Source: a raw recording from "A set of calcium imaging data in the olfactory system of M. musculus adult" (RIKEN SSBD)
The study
Two-photon GCaMP imaging in living adult mice of sensory neurons, their axon terminals in olfactory bulb glomeruli, and mitral/tufted (M/T) cells, comparing activity during nasal airflow (natural, pulsed or continuous) and during odors at several dilutions.

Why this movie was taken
It is one recording of that collection, with benzaldehyde 1:100000 under periodic airflow, one artificial sniff per 0.6 s; a continuous-airflow counterpart exists. Odor, dilution, airflow and cell type (M/T dendrites in glomeruli) are inferred. The GCaMP variant is not recorded. Both panels show the same 509 x 24 µm strip, 0.66 µm per pixel. Top: gray fluorescence, fixed contrast, gamma 0.8, lightly smoothed. Bottom: dF/F against the mean of 41-46 s, 4 µm blur, offset not subtracted; black no change, red +30%, yellow +80%, white +150% or more, blue -25%, cyan -50%. 188 frames, 0.106 s apart, each the mean of 3 scans, cover 41.0-60.8 s of 315 s. Odor onset near 48 s (first of six presentations) is inferred from other sampled trials; no stimulus or breathing trace exists. No motion or bleaching correction; no structure is labelled.

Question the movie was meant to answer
Does fluorescence in the strip change over time, in relation to the airflow cycle or the inferred odor time, and if so where?

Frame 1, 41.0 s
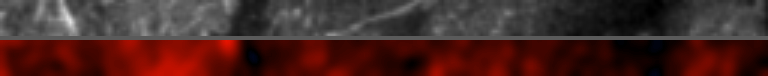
The strip probably crosses several olfactory bulb glomeruli, where mitral and tufted (M/T) cells spread their apical dendritic tufts. In each glomerulus, axons of sensory neurons sharing one odorant receptor release glutamate onto these tufts. Periglomerular and short-axon cells shape that input, and M/T cells carry the output to cortex. GCaMP brightens as calcium enters active dendrites, lagging and smoothing the spikes. Mottled neuropil and thin, bright processes fit tufts and dendrite shafts; the dark gaps may be blood vessels or unlabelled tissue.

Nasal airflow alone can drive this circuit. Sensory neurons are mechanosensitive to varying degrees, and in earlier rodent work airflow evoked responses in about half of all glomeruli (PMC13116878). The experiment asks whether M/T calcium follows each 0.6 s artificial sniff, and how dilute benzaldehyde, expected near 48 s, changes that.

Before the odor, the tissue is already active. Calcium signal stands about 18% above its own baseline mean across a broad neuropil domain bordering the first dark gap, and up to 28% at its brightest spot, with weaker, patchier elevation of about 10% beyond it and little in the gaps. This could be an airflow-locked peak, spontaneous network activity, or partly a focus shift; one frame cannot separate them. The gaps staying near zero argues against a uniform brightness change.

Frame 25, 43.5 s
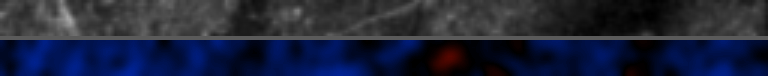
The M/T dendrites' calcium swings repeatedly above and below its mean before any expected odor. In the neuropil bordering the first gap, signal peaks at 41.0, 41.5, 42.2, 42.7 and 43.3 s, about 7 to 18% above the mean, sinks about 13 to 17% below it in between, and is falling again at 43.5 s. The spacing is close to 0.6 s, so each artificial sniff probably drives a brief volley of sensory input that then decays. Without an airflow trace, that link stays a guess. Values below the baseline mean are probably troughs, not proof of inhibition.

Most domains move together: the strip's near end, the dendrites just beyond the first gap and the neuropil past the second gap rise and fall in near unison with the first, as one airflow volley reaching many glomeruli would produce. The neuropil beyond the oblique shaft follows more loosely. At 42.7 s it stays near its mean while the shaft brightens along its length, and at 43.1 s it is slightly raised while its neighbours are low. It may receive weaker or differently timed input. Breathing-linked focus shifts could still contribute, particularly in the thin shaft.

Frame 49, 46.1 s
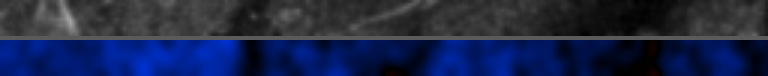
The M/T dendrites are still cycling with no lasting change in level, as expected if airflow alone drives them before the odor. In the neuropil before the first gap, calcium peaks at 44.0, 44.6, 45.1 and 45.8 s, about 12 to 23% above its mean, and sinks 12 to 18% below it between those peaks and again by 46.1 s. Averaged over several cycles the level stays at its mean, and the period is 0.60 s. In the continuous-airflow recording of the same tissue this rhythm is absent before the odor, so it depends on the airflow pulses. That strengthens the case for sniff-driven volleys of receptor input, though pulsed air could also move the tissue. Sideways displacement is well under 0.1 µm; a focus shift is not excluded.

The shaft and the tissue bordering the second gap run slightly ahead, by roughly 0.06 s. This explains why, at 44.0 s, the shaft has already faded while the neuropil is high. Because the nearly dark gap shares this lead, it need not be staggered glomerular input; a rhythmic focus shift would also repeat, so the timing is least secure at the thin shaft.

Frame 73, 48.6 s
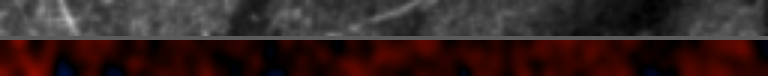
The M/T dendrites keep following the airflow rhythm, with no distinct odor response yet. In the neuropil before the first gap, calcium makes a weak peak of about 5% at 46.4 s, then stronger ones of 17% at 46.9 s, 10% at 47.6 s and 19% at 48.2 s, falling 12 to 14% below its mean between them. The peak heights vary from sniff to sniff, and the one after the expected odor onset is within the earlier pre-odor range. At 48.6 s weak elevation spreads along most of the strip; this could be early odor drive or simply the next sniff's rise.

Tissue movement may contribute too. At 48.2 s the oblique shaft fades while surrounding neuropil is raised, and at 47.8 s a point in the first gap brightens as neuropil dims, both compatible with a small focus shift, although the shaft also tends to run slightly ahead in every cycle. The neuropil beyond the shaft stays near its mean at 46.5 to 46.7 s while the other domains sink below theirs, and its swings are smaller throughout. It therefore seems more weakly driven by airflow than its neighbours, rather than running on a fixed delay.

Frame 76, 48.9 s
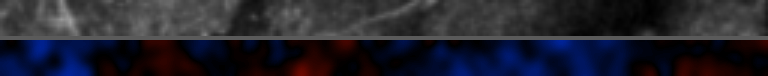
The M/T dendrites near the first gap complete another brief calcium pulse, seen here as it rises and falls. From weak elevation at 48.6 s, the neuropil before the gap climbs to about 16% above its mean within about 0.1 s, reaching 25% in its brightest patch, fades to about 10% at 48.8 s and is patchily near its mean by 48.9 s. The neuropil beyond the second gap pulses with it, so separate glomeruli probably share one airflow-driven volley. This comes about 0.5 s after the 48.2 s peak, close to the sniff period, and is no stronger than pre-odor peaks. The weak elevation at 48.6 s was therefore more likely this sniff's rise than early odor drive.

The tissue between the oblique shaft and second gap is already falling while those domains peak, as in earlier cycles, so timing may differ. But the dark gap dims too, and the shaft dims, so movement may contribute. The fall itself is no faster than in earlier cycles, so its speed alone does not argue against calcium.

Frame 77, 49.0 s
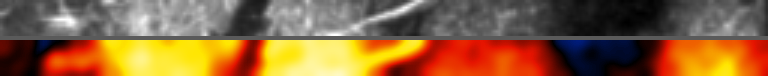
The M/T dendrites now produce a much larger calcium response, probably the first to benzaldehyde. Within about 0.1 s, neuropil on both sides of the first gap goes from patchily near or slightly below its mean to roughly 85–105% above it, about four times any earlier sniff-rhythm peak. The oblique shaft brightens along its length, as expected if synchronous receptor input drives the tufts to fire and calcium enters through voltage-gated channels.

The response is graded: about 35% in neuropil beyond the shaft, 60% past the second gap, and little at the strip's near end, probably reflecting differences in glomerular odor sensitivity or lateral inhibition. The second gap stays near or slightly below its mean, arguing against uniform brightening.

The rise comes about 0.3 s after the last small pulse, earlier than a 0.6 s cycle predicts, which fits odor arrival. The lower part of the near-end process lights up first, so its apparent shape changes, but the tissue does not shift sideways measurably at onset and the same part lights up in the continuous-airflow recording. That favours a local calcium rise over movement; whether the signal persists will help decide.

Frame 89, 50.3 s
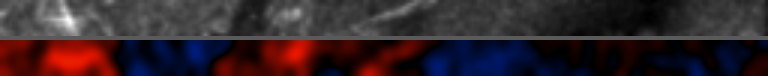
The M/T dendrites answer the probable odor in two large calcium pulses rather than with one smooth rise. Neuropil on both sides of the first gap reaches 150% or more above its mean at 49.2 to 49.3 s, drops to about 40–45% at 49.6 s, peaks again roughly one sixth lower at 49.8 to 49.9 s, and is patchily near its mean by 50.3 s. The 0.6 s spacing matches the sniff, so each sniff may deliver a fresh volley of odor-driven receptor input, summing on calcium left from the last; both peaks come about 0.1 s ahead of the earlier rhythm, as stronger input might produce. However, under continuous airflow the same tissue also gives two large pulses, about 0.65 s apart, so pulsed odor delivery alone could pace them.

The second gap stays close to its mean through both peaks, so the pulses are not uniform brightening. The strip's near end lags its neighbours by about 0.1 s on both upstrokes and responds least. The weaker second pulse and later collapse may reflect receptor adaptation, inhibition or odor ending. The near-end process decays more slowly, still about 23% raised, and does so under continuous airflow too, which suggests longer-lasting calcium in that dendrite.

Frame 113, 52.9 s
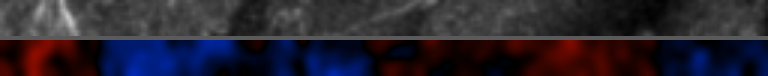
The M/T dendrites that answered most strongly fall below their pre-odor level and, for about a second, nearly lose their airflow-driven pulses. Before the first gap, calcium drops to about 26% below its mean by 50.7 s and swings only about 9 percentage points through 51.5 s, against 30 or more before the odor; just beyond the gap it sits 15–18% low with almost no swing. The strip's near end keeps most of its rhythm, so the airflow pulses continue. From 51.8 s the first domain pulses again, from troughs near 25% below to within 4–10% of its mean, while its cycle average is still about 15% low at 52.3 s.

Inhibition from periglomerular or granule cells, spike afterhyperpolarization, or adapted receptor input could each cause this; the movie cannot separate them. In mice, suppressed M/T calcium nearly always accompanies reduced glutamate input (PMC8059884), which favours weaker input. The neuropil beyond the oblique shaft stays near its mean and rises about 14% at 51.2 s, arguing against uniform dimming. It had answered the odor clearly, so suppression does not simply follow response size. A focus shift may deepen the drop in the thin shaft, but the selective loss of pulses in odor-responsive domains favours a neural cause.

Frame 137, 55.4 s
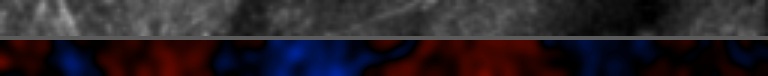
The M/T dendrites before the first gap continue their airflow-driven calcium pulses on a lowered floor, with peaks slowly recovering. At 53.0, 53.6, 54.2 and 54.8 s this neuropil climbs to within about 4% of its mean, and at 55.4 s it reaches about 5% above, the first clear peak over the pre-odor level since the response. Between them, at 53.3, 53.8, 54.4 and 55.1 s, it still sinks about 21% below. The swing of about 17–27 percentage points approaches the pre-odor size while the cycle average remains about 10–13% low. The sniff-evoked part therefore seems to recover before the low level between sniffs, probably as inhibition wanes or receptor input recovers from adaptation.

Recovery is uneven: the dendrites just beyond the first gap pulse only weakly and stay about 7% low at 55.4 s, while those beyond the oblique shaft are slightly raised, by 5–7%, at both 54.1 and 55.4 s. This could reflect glomerulus-specific inhibition or input. However, the shaft and near-end process fade together at 53.3 and 55.0 s, so rhythmic focus shifts may deepen some troughs.

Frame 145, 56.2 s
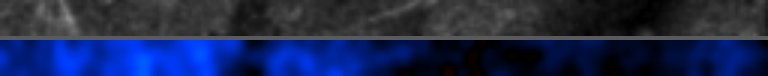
The M/T dendrites complete one more airflow-paced calcium cycle, still from a suppressed floor. In neuropil before the first gap, calcium falls from its 55.4 s peak to about 18–19% below its mean by 55.6 to 55.7 s, climbs back only to about the mean at 55.9 s, then drops to about 23% below by 56.2 s. The 0.5 to 0.6 s between peaks fits one sniff, but this peak is weaker than the last. Recovery is therefore less steady than I suggested at 55.4 s, perhaps because receptor input or inhibition varies from sniff to sniff.

Neuropil beyond the oblique shaft also peaks at 55.9 s but stays near its mean at 56.2 s, consistent with weaker suppression there. The tissue bordering the second gap brightens first, at 55.7 to 55.8 s. As the dark gap also narrows then, tissue moving into focus explains this at least as well as earlier input. The shaft's brightening and fading within the cycle could likewise come from rhythmic movement.

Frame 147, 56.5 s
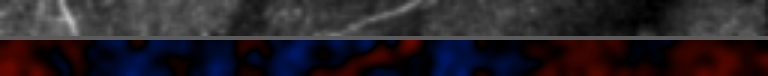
The M/T dendrites begin the next airflow-paced calcium rise, about 0.6 s after the 55.9 s peak. In neuropil before the first gap, calcium climbs from about 23% below its mean to about 14% below by 56.4 s, then to patchily near or slightly below it by 56.5 s. Each sniff probably still delivers receptor input, but the dendrites reach no more than baseline, so recovery from the post-odor suppression remains incomplete there. The strip's near end and the neuropil past the second gap rise further, to about 6–8% above their means.

Movement again complicates the timing. The tissue bordering the second gap brightens first, as it did one cycle earlier, and the oblique shaft becomes visible over a longer stretch, which calcium entry alone would not readily explain. The neuropil just beyond the shaft instead slips slightly below its mean, although it peaked with the others at 55.9 s. That could reflect local inhibition or a focus shift, and it argues against uniform brightening.

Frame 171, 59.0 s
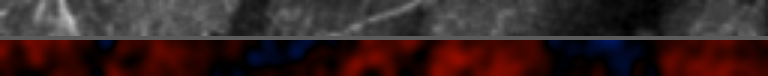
The M/T dendrites are again making above-baseline calcium pulses at the airflow rhythm, but their calcium still drops well below the pre-odor mean between sniffs. In neuropil before the first gap, peaks grow from about 5% above its mean at 57.1 and 57.7 s to 7% at 58.4 s and 9% at 58.9 s, while the troughs stay about 18–19% below, as at 57.4 and 58.6 s. Sniff-driven receptor input probably persists, while incomplete recovery from inhibition or adaptation could keep the floor low; the cycle average is still about 7% below its pre-odor level. No pulse approaches the probable odor response.

Recovery remains uneven. The dendrites just beyond the first gap only approach their mean at most peaks, whereas neuropil beyond the oblique shaft stays near its mean in most troughs and rises about 11% at 59.0 s, consistent with weaker suppression there. However, the shaft nearly disappears at 58.6 s and returns at 59.0 s, so rhythmic focus shifts may exaggerate the troughs. The low floor, now no deeper than the troughs before the odor, is therefore weaker evidence for lasting inhibition than the immediate post-odor drop.

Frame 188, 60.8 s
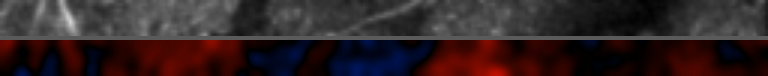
The M/T dendrites keep pulsing at the airflow rhythm about 11 s after the probable odor response, with no second large response. In neuropil before the first gap, calcium peaks about 4% above its mean at 59.5 s, 7% at 60.2 s and 10% at 60.7 s, and sinks about 17–19% below between them. Every expected sniff has its peak; at 59.6 s the pulse is already falling. Each sniff probably still delivers receptor input, with a strength that varies modestly from sniff to sniff.

Dendrites between the first gap and the oblique shaft remain patchily below their mean even at 60.2 and 60.8 s, suggesting local inhibition or weaker input. Neuropil beyond the shaft reaches about 12% at 59.5 s and 10% at 60.8 s but falls about 7–9% below its mean at 59.9 and 60.5 s, so its trough resistance, noted at 59.0 s, was not consistent.

The shaft fades at 59.6 to 59.9 s, and the second gap brightens slightly as neuropil dims at 59.3 s, so movement may still shape these swings.

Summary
Olfactory sensory neurons release glutamate onto the M/T tufts in each glomerulus, local interneurons shape that input, and GCaMP reports the resulting dendritic calcium. From 41 to 48.9 s the M/T dendrites pulsed every 0.60 s, to about 5–23% above their mean before the first gap, probably because each artificial sniff drives mechanosensitive or background receptor input. From 49.0 s they responded far more strongly, probably to benzaldehyde. Neuropil on both sides of the first gap reached 150% or more at 49.3 s, fell to about 40% at 49.6 s and peaked again, about one sixth lower, at 49.8–49.9 s. Calcium then fell about 26% below the mean by 50.7 s, and the airflow pulses nearly vanished there until about 51.6 s while persisting at the strip's near end, consistent with inhibition, afterhyperpolarization or reduced receptor input. Pulses returned before the first gap from 51.8 s, more slowly just beyond it, and reached 7–10% by 60.2–60.7 s, with the cycle average still about 6% low. Rhythmic focus shifts may add to the swings, especially in the thin shaft; sideways movement was negligible.

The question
The movie answers it largely yes. One large response stands out at 49.0–50.2 s, strongest on both sides of the first gap, weaker beyond the oblique shaft and past the second gap, and least at the strip's near end. The second gap stayed near its mean, which argues against uniform brightening. The response begins about 1 s after the inferred onset, so odor is the likely cause, but one presentation without a stimulus trace cannot prove it. A 0.60 s rhythm runs before and after it along most of the strip, largest before the first gap and weakest in the gaps. The same tissue under continuous airflow lacks this rhythm, so it depends on the airflow pulses, yet still gives two large odor pulses about 0.65 s apart, so those two need not be paced by sniffs. The loss of airflow pulses only in odor-responsive domains after the odor favours a neural origin there. Focus shifts remain possible in the shaft and gap edge, which run about 0.06 s ahead.

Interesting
1. The strongest responders fell below baseline after the odor and briefly lost their airflow pulses (50.7–51.6 s). This could be interneuron inhibition, afterhyperpolarization or receptor adaptation; in other work, suppressed M/T calcium nearly always accompanied reduced glutamate input (PMC8059884). A shorter, shallower drop also follows the odor under continuous airflow. I am fairly sure of a real drop, but unsure of its cause. Repeated trials with motion correction, receptor-terminal or glutamate imaging and local GABA blockade would help.

2. At 50.3 s the near-end process and a compact patch just beyond the first gap stayed raised while neuropil before the gap and beyond the shaft was at or below its mean. Individual dendrites or cells may hold calcium longer or escape inhibition. The near-end process decays slowly under continuous airflow too, so my confidence in the slow decay is moderate, and low for its cause. Sparse labelling with a second, calcium-insensitive fluorophore would test it.

3. The second odor pulse (49.8–49.9 s) was weaker than the first (49.3 s), as it also was under continuous airflow. Adaptation or recruited inhibition could favour the first pulse, or odor delivery may have been ending. I am sure of the two pulses, less of the explanation. Longer odor pulses with recorded airflow and odor concentration would separate these.

